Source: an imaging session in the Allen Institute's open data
# Cholinergic axons in motor cortex flash at the moving spout and stay high through licking

A mouse was asked to pull a water spout towards its mouth using the activity of one neuron in its motor cortex. Among the cell bodies ran a second labelled population: the thin axons that bring acetylcholine up from the basal forebrain. One might expect those axons to single out the reward, or the success of the neuron that earned it. In this session their response depended more on what they were already doing. They flashed together when the spout took a step after a pause, and rose as the mouse began to lick. Once they were high, neither a step nor water raised them much further.

The design of the task made this easy to see. The trigger for moving the spout lay within the measurement noise of the chosen neuron, so four steps in five came while that neuron was apparently silent. The mouse thus received hundreds of irregular, unearned nudges, many of which caught the axons at a quiet moment.

## The circuit and the task

Cholinergic neurons of the basal forebrain are the main source of acetylcholine in the cortex, where it changes how excitable cells are and how readily synapses alter. Other work shows that their axons share a signal that follows arousal and movement across millimetres of cortex (Collins et al., 2023, eLife). The cells also respond to cues that predict reward and to surprising rewards (Hegedüs et al., 2022, iScience). They are therefore candidates for telling the cortex when to learn.

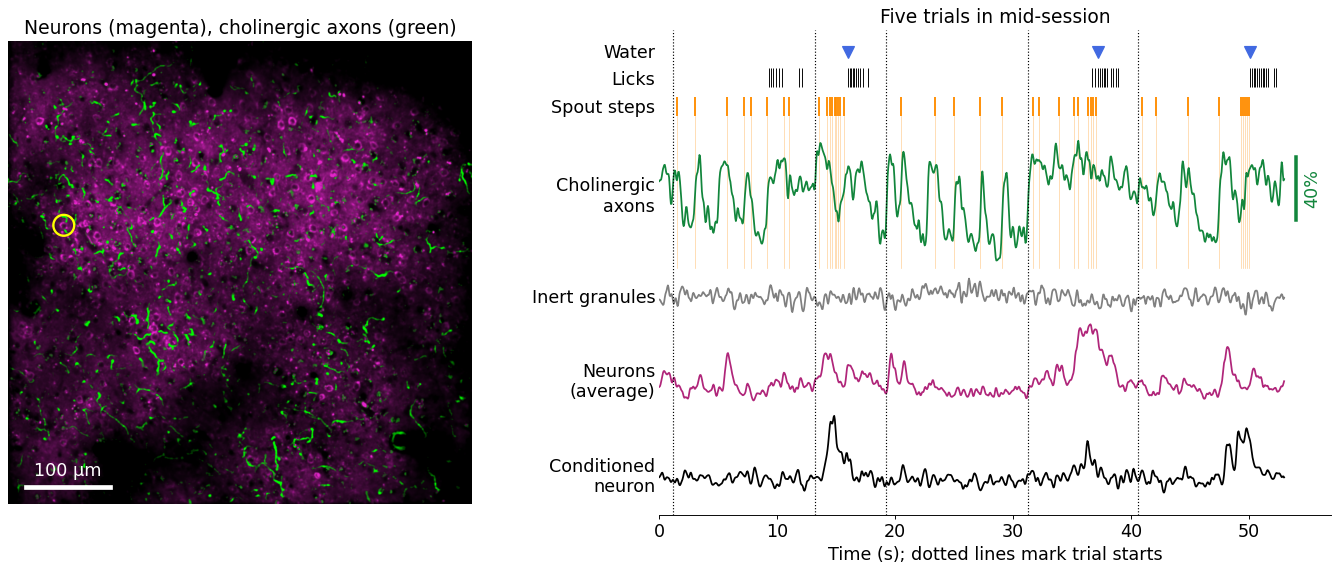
The animal was a 16-week-old male whose cortical neurons, presumably mostly excitatory cells, made the red calcium indicator jRGECO1a. Five weeks earlier, a virus had been injected at coordinates in the rear of the basal forebrain so that cholinergic cells would send the green indicator jGCaMP8s down their axons. A patch of primary motor cortex 0.56 mm wide was imaged 19 times a second for 16 minutes, yielding 227 active neurons. Depth and training history were not recorded; the task is normally run in layer 2/3.

One cell, the conditioned neuron, is ringed in the picture. Each trial began with the spout withdrawing and a tone. Whenever the neuron's fluorescence was above a threshold, it drove the spout forward in steps, faster the brighter it was. The threshold sat at about the cell's median resting brightness, as is standard for this task (Daie et al., 2026, bioRxiv preprint). Nine steps within ten seconds, followed by a lick, released water. The mouse was rewarded on 74 of 88 completed trials. It succeeded on all of the first 20, at about which point the experimenter made the spout harder to move, and on 54 of the remaining 68.

The axon signal is calcium pooled over many fibres, not acetylcholine release itself, and its changes are given as percentages of its session mean. The tissue also holds glowing granules, presumed inert, which show what brain movement alone does to a small bright object. All measurements come from this one session in one mouse.

## A lone step of the spout sets off a cholinergic pulse

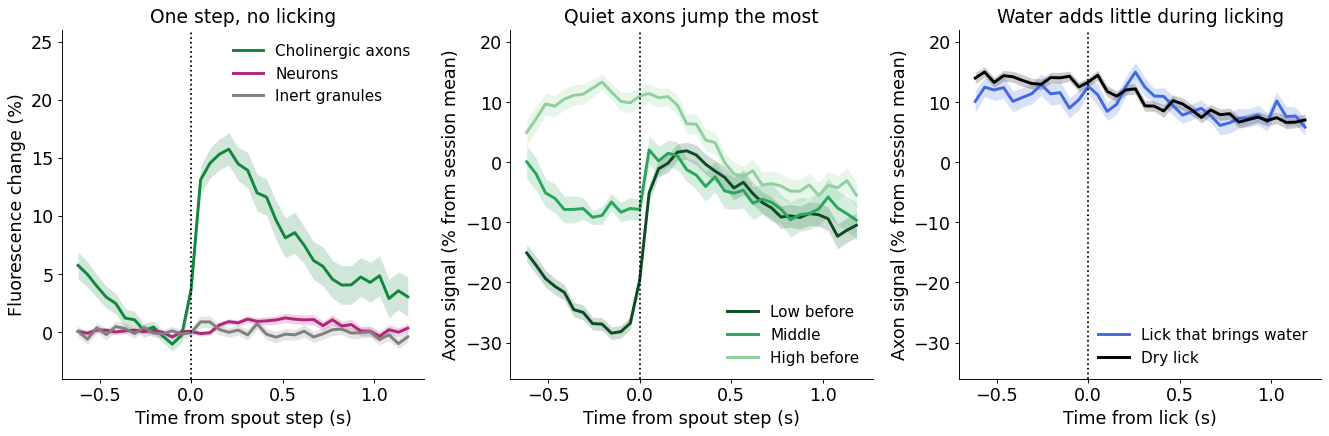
The cleanest cases were 214 steps that followed a pause of at least 0.7 seconds, with no lick within a second on either side. The axons brightened by 14.6%, with a standard error of 1.2%. (Counting more or less of the background glow as axon would make this 10% to 27%, and rescale the other axon percentages with it.) They completed most of the rise within about a tenth of a second, peaked at 0.2 seconds and fell halfway back by about 0.6 seconds. Randomly shifted step times never produced more than 2.7%. The start of a trial, when the spout withdrew and the tone sounded, gave a pulse of the same size, 15%.

The axons acted together. The signals from the left and right halves of the field correlated at 0.87. Of 81 small patches containing axon, 86% brightened on average after a step, and none dimmed significantly. Distant patches resembled each other as much as near ones did, although single patches were noisy. Some of this unity may reflect a few parent cells branching widely.

Movement of the tissue does not explain the pulse. The granules changed by 0.4%, and the pulse was still 13% on the steps when the brain was stillest.

The neurons lying among these axons barely responded. Their average fluorescence rose by 0.4% over the same interval, and only one to five of the 227 responded reliably, depending on the test. On held-out data, the axon signal distinguished a step from a quiet moment 73% of the time. All the neurons together managed 53%, which is within chance. With 55 similar steps that led to licking included, about one neuron in eight responded.

The pulse therefore probably reaches motor cortex from elsewhere, without being prompted by the local cells. A motorised step can be heard, and in the published task a pole on the spout touches the whiskers. Cholinergic cells in the rear of the basal forebrain are known to be especially responsive to sounds and to face movements (Robert et al., 2021, eLife). A fast sensory route is one explanation, and a flinch is another: the brain jiggled about a fifth more just after a step, and larger jiggles came with larger pulses.

## Quiet axons jump, while active ones climb no further

The size of the pulse depended on the recent past. A step after more than 1.2 seconds of stillness raised the axons by 19%. A step within 0.7 seconds of the previous one gave no net rise, and only offset the decay that would otherwise have followed. Axons that were low beforehand jumped by 26%, whereas equally low moments without a step were followed by little change. Axons that were already high did not climb further, though a step slowed their decline.

A ceiling, in the cells or in the indicator, could account for much of this. But a longer pause gave a larger pulse even at the same starting level, so the pathway may also adapt within a second, perhaps through depressing synapses or the after-hyperpolarisation that follows a burst of spikes. In 21 rapid runs of steps, the signal fell by 8% between the first step and the fourth. Most of those runs began in a burst of cortical activity, however, and the axons may simply have subsided with it.

This matters for the task. The axons rose by about 12% as the conditioned neuron began to fire, so they were already high when the spout followed, often in a quick run. The 156 steps that followed detectable activity in the neuron changed the axon signal by −2%. The other 626 steps raised it by 7%. The level reached afterwards was similar for both, 8% and 6% above the mean.

At the same starting level and after the same pause, the two kinds of step differed by less than one percentage point. The axons thus gave no sign of telling an earned step from an unearned one.

## Licking recruits the axons, and water finds them already high

At the start of a bout of licking the axons rose by 19%. They were halfway up 0.2 seconds before the tongue first touched the spout. More than four bouts in five began within half a second of a step, so part of that early rise probably belongs to the step. But the six bouts with no step or reward nearby showed a rise as well.

Water added little on top. Across all 74 rewards the signal rose by 2.9 ± 1.3%. On 41 trials the mouse was already licking steadily when water came. The rewarded lick then changed the signal by 0.3 ± 1.5%, against −1.2 ± 0.6% for comparable dry licks. On 19 trials where the mouse had not just been licking, the last step, the lick and the water together raised it by about 14%. Licking, steps and trial starts uniquely predicted about 10%, 6% and 5% of the signal's variance on held-out trials. Water predicted 0.4%.

This does not show that the axons prefer steps to water. Water always came with a lick, typically 0.14 seconds after the last step, when the axons were already about 10% above their mean. Lone steps that started from that level raised them by only about 4%, much as water did, and 104 steps taken during licking raised them not at all. They could go higher, reaching 20% during the cortical bursts described below, but neither event took them there.

The water was also well predicted by the approaching spout. Weak cholinergic responses to anticipated rewards have been seen in the cell bodies (Robert et al., 2021), although other recordings found clear responses even to expected water (Hegedüs et al., 2022). No surprise rewards were given, so the session shows only that expected water adds little to axons that are already active.

## The troughs deepen while the peaks hold

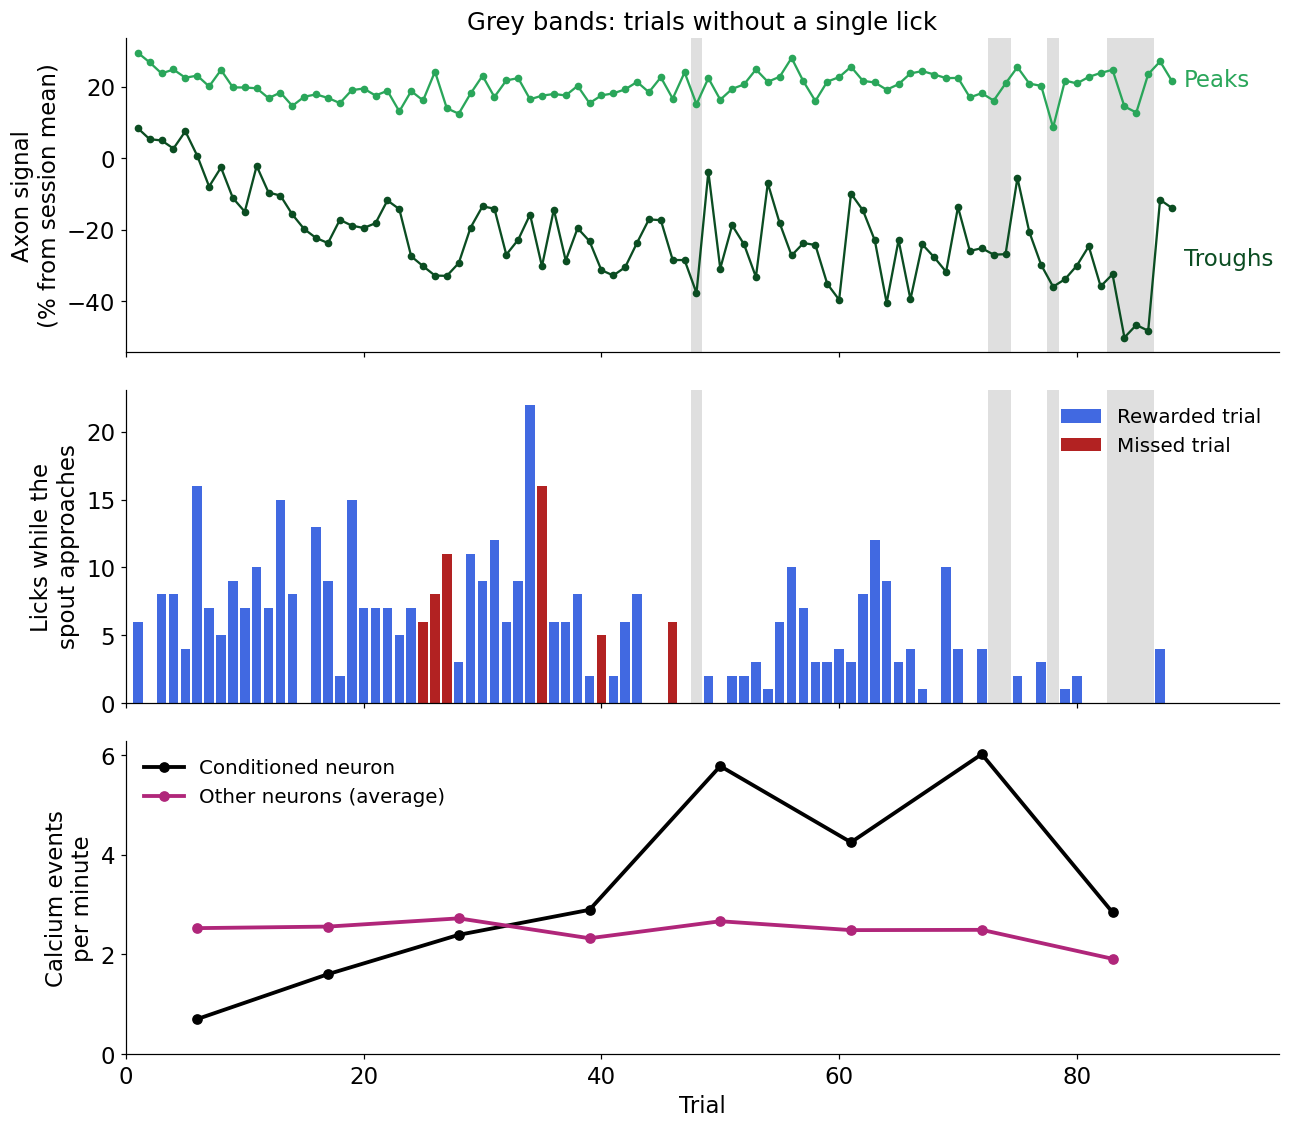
In the opening trials the axons stayed almost continuously high. Within a few minutes they began to drop between events, and the signal became a series of pulses rising from a low floor. From the first quarter of the session to the last, the peaks (the 95th percentile) stayed at 21% and 22% above the mean. The troughs (the 5th percentile) sank from 15% below it to 35% below. These values allow for a 13% fading of the granules: in raw brightness the peaks faded by about that much, and the troughs by far more.

Part of the change arose because steps became sparser, leaving more time for each pulse to decay. Yet at a fixed delay after a step, with no licking, the signal still fell from 3% below the mean in the first quarter to 12–15% below in the second half.

The mouse was changing too. On rewarded trials it licked 7.7 times during the spout's approach in the first quarter, and 2.1 times in the last. Its first six misses all included licking. Its last eight included no lick that touched the spout, and in those trials the axons averaged 12% below the mean, against about zero on rewarded trials from the same period. Even then, a lone step produced a pulse of 21%. The axons went on registering the spout when the mouse had stopped licking it.

A reasonable guess is that two drives converge on these cells: a sustained one that fades with arousal or thirst, and a brief sensory one that persists. The link to motivation is not established. Once their shared drift over time was removed, trough depth and licking were unrelated from trial to trial (correlation 0.06).

## The conditioned neuron doubled its rate, but noise did much of its job

The conditioned neuron produced 2.0 calcium events per minute in the first half of the session and 4.6 in the second, a difference unlikely under shuffling of trials (p = 0.007), though it fell back below 3 in the last eleven trials. The other neurons stayed near 2.5 per minute. Its increase ranked 11th among the 227 cells, and its resting brightness hardly changed. This resembles the selective increase reported for the task across many mice (Daie et al., 2026).

Its activity did help. After trial 20, the spout took 2.4 steps per second when the neuron was active, and trials containing one of its events lasted a median of 6.1 seconds, against 8.8 seconds for the rest.

But the spout took 0.92 steps per second when the neuron was silent, and success required only 0.9. The silent cell's noisy fluorescence lay above threshold 29% of the time. In all, 45 of the 74 rewards came on trials with no detected event, although single spikes could have gone unseen.

Two further facts argue for caution about learning. The success rate did not recover as the neuron became more active: after 22 rewards out of 22 in the easier first quarter, the others yielded 17, 20 and 15. And during 80 seconds of rest before the task, enough for only a handful of events, the neuron had been about as active as in the second half. The rise could be learning, or a return to its usual rate after a quiet start.

## The cortex bursts only when the axons are high

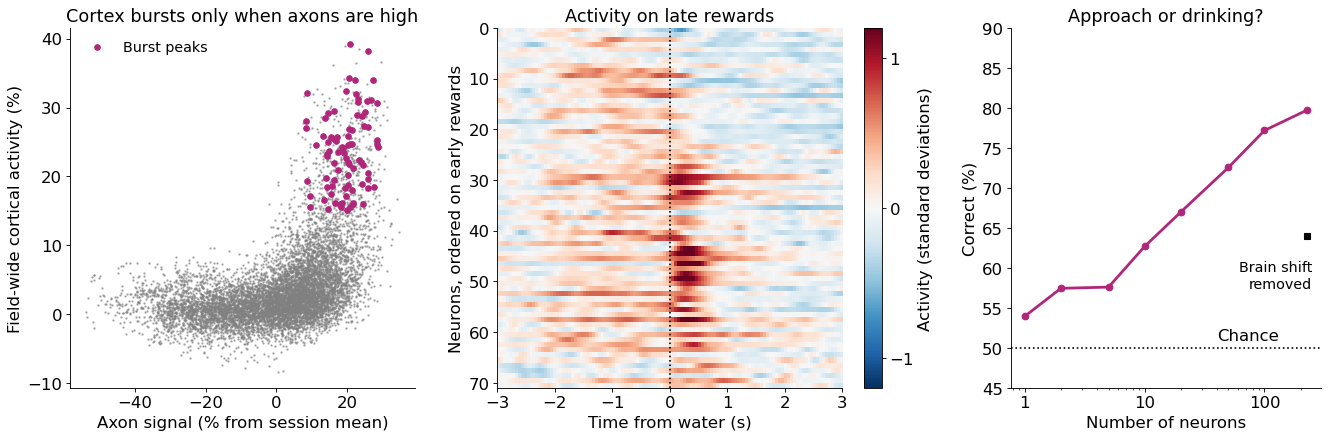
The most prominent cortical events were 84 bursts that lit up the whole field, lasting about 0.7 seconds on average. About 17% of neurons were active in a burst, against 4% at quiet moments. Every one of the 84 peaked while the cholinergic signal was above its median. With the two signals shifted in time, that share never exceeded 69%. Leakage of red light into the green signal was too small to account for it.

The reverse did not hold. Bursts occupied only 13% of the time that the axons spent above their median, and about a third of the time that they spent in their top tenth. High cholinergic activity was evidently not enough to ignite the circuit. This agrees with visual cortex, where stimulating cholinergic axons did not by itself drive neurons; it strengthened responses to other inputs in layer 5, but not in layer 2/3 (Yogesh and Keller, 2024, eLife).

Acetylcholine might permit the bursts, but a shared cause is at least as likely. The brain jiggled nearly twice as much as usual during bursts, which suggests body movements that recruit basal forebrain and motor cortex together. At the start of licking the axons led the neurons by about 0.2 seconds, though their faster indicator and the preceding step could produce much of that lead.

The conditioned neuron was tied to these events. Of its 53 calcium events, 58% fell in or beside a burst, against 38% for neurons in general and 11% expected by chance. It joined 10 of 43 bursts in the first half and 20 of 41 in the second. But the bursts had lengthened from about 0.5 to 0.9 seconds, and the average neuron also joined more of them, 25% against 17%. The conditioned neuron's events outside bursts nearly doubled too, so its gain was not specific to bursts.

## Local neurons mark the arrival of water, then quieten

Unlike the axons, the neurons told a rewarded lick from a dry one. After water arrived, 42 of them (19%) gave a brief response that peaked at about 0.35 seconds. Dry licks within a bout did not evoke it, although many of these cells rose more weakly when a dry bout began. Then, while the mouse drank at about five licks a second, 64 neurons (28%) fell from their level during the approach to about their resting level, and only two rose. By comparison, 80 neurons (35%) brightened when a bout of licking began. This patch of cortex seems concerned with starting and switching actions more than with sustaining the licking rhythm. The response to water may reflect the change from reaching with the tongue to swallowing, and need not signal value.

The order of activity was coarse: one group was active during the two seconds before water, and another just after it. Among 71 neurons with clear timing on the first half of the rewards, a cell's profile correlated at a median of 0.60 with its own profile on the second half, against 0.36 with those of other cells. The order of their peaks was loosely preserved (rank correlation about 0.4).

Single cells were unreliable witnesses. Given one second of activity from a held-out trial, one randomly chosen neuron told approach from drinking 54% of the time. Ten neurons reached 63%, fifty reached 73%, and all 227 reached 80%. The diffuse glow of the surrounding fibres alone gave 72%. The quietening during drinking was largely shared across the field: only 29 of the 64 decreases survived subtracting all of that glow, and five survived removing the field-wide signal. Most water responses survived both.

These cortical results are more exposed to movement than the axon results. The brain shifted slightly when drinking began, and that shift alone identified drinking 91% of the time. Of 230 spots containing granules, 15 appeared to brighten at reward and at least as many to dim. Removing everything that covaried with the shift left 33 of the water responses and 52 of the decreases, and lowered the readout to 64%. That also discards real movement-related activity, so the truth probably lies between the two figures.

## What this suggests

In this mouse, cholinergic axons and the neurons around them rose together during bursts and at the start of licking, but parted at other times. A lone step lifted the axons and left the neurons nearly still. Water during licking excited a fifth of the neurons and added little to axons that were already high. The axons behaved like a shared alerting signal with a limited range.

If acetylcholine helps this circuit learn, one possibility is that it does so through timing. Of the conditioned neuron's events, 83% came while the axons were above their median, so its synapses may have been open to change at the right moments. But so did 77% of all neurons' events, and some other signal would have to pick out the useful cell and say whether the outcome was good. That is a guess. Replaying spout steps outside the task, giving unexpected water while the axons are quiet, and silencing the axons during conditioning would test it.

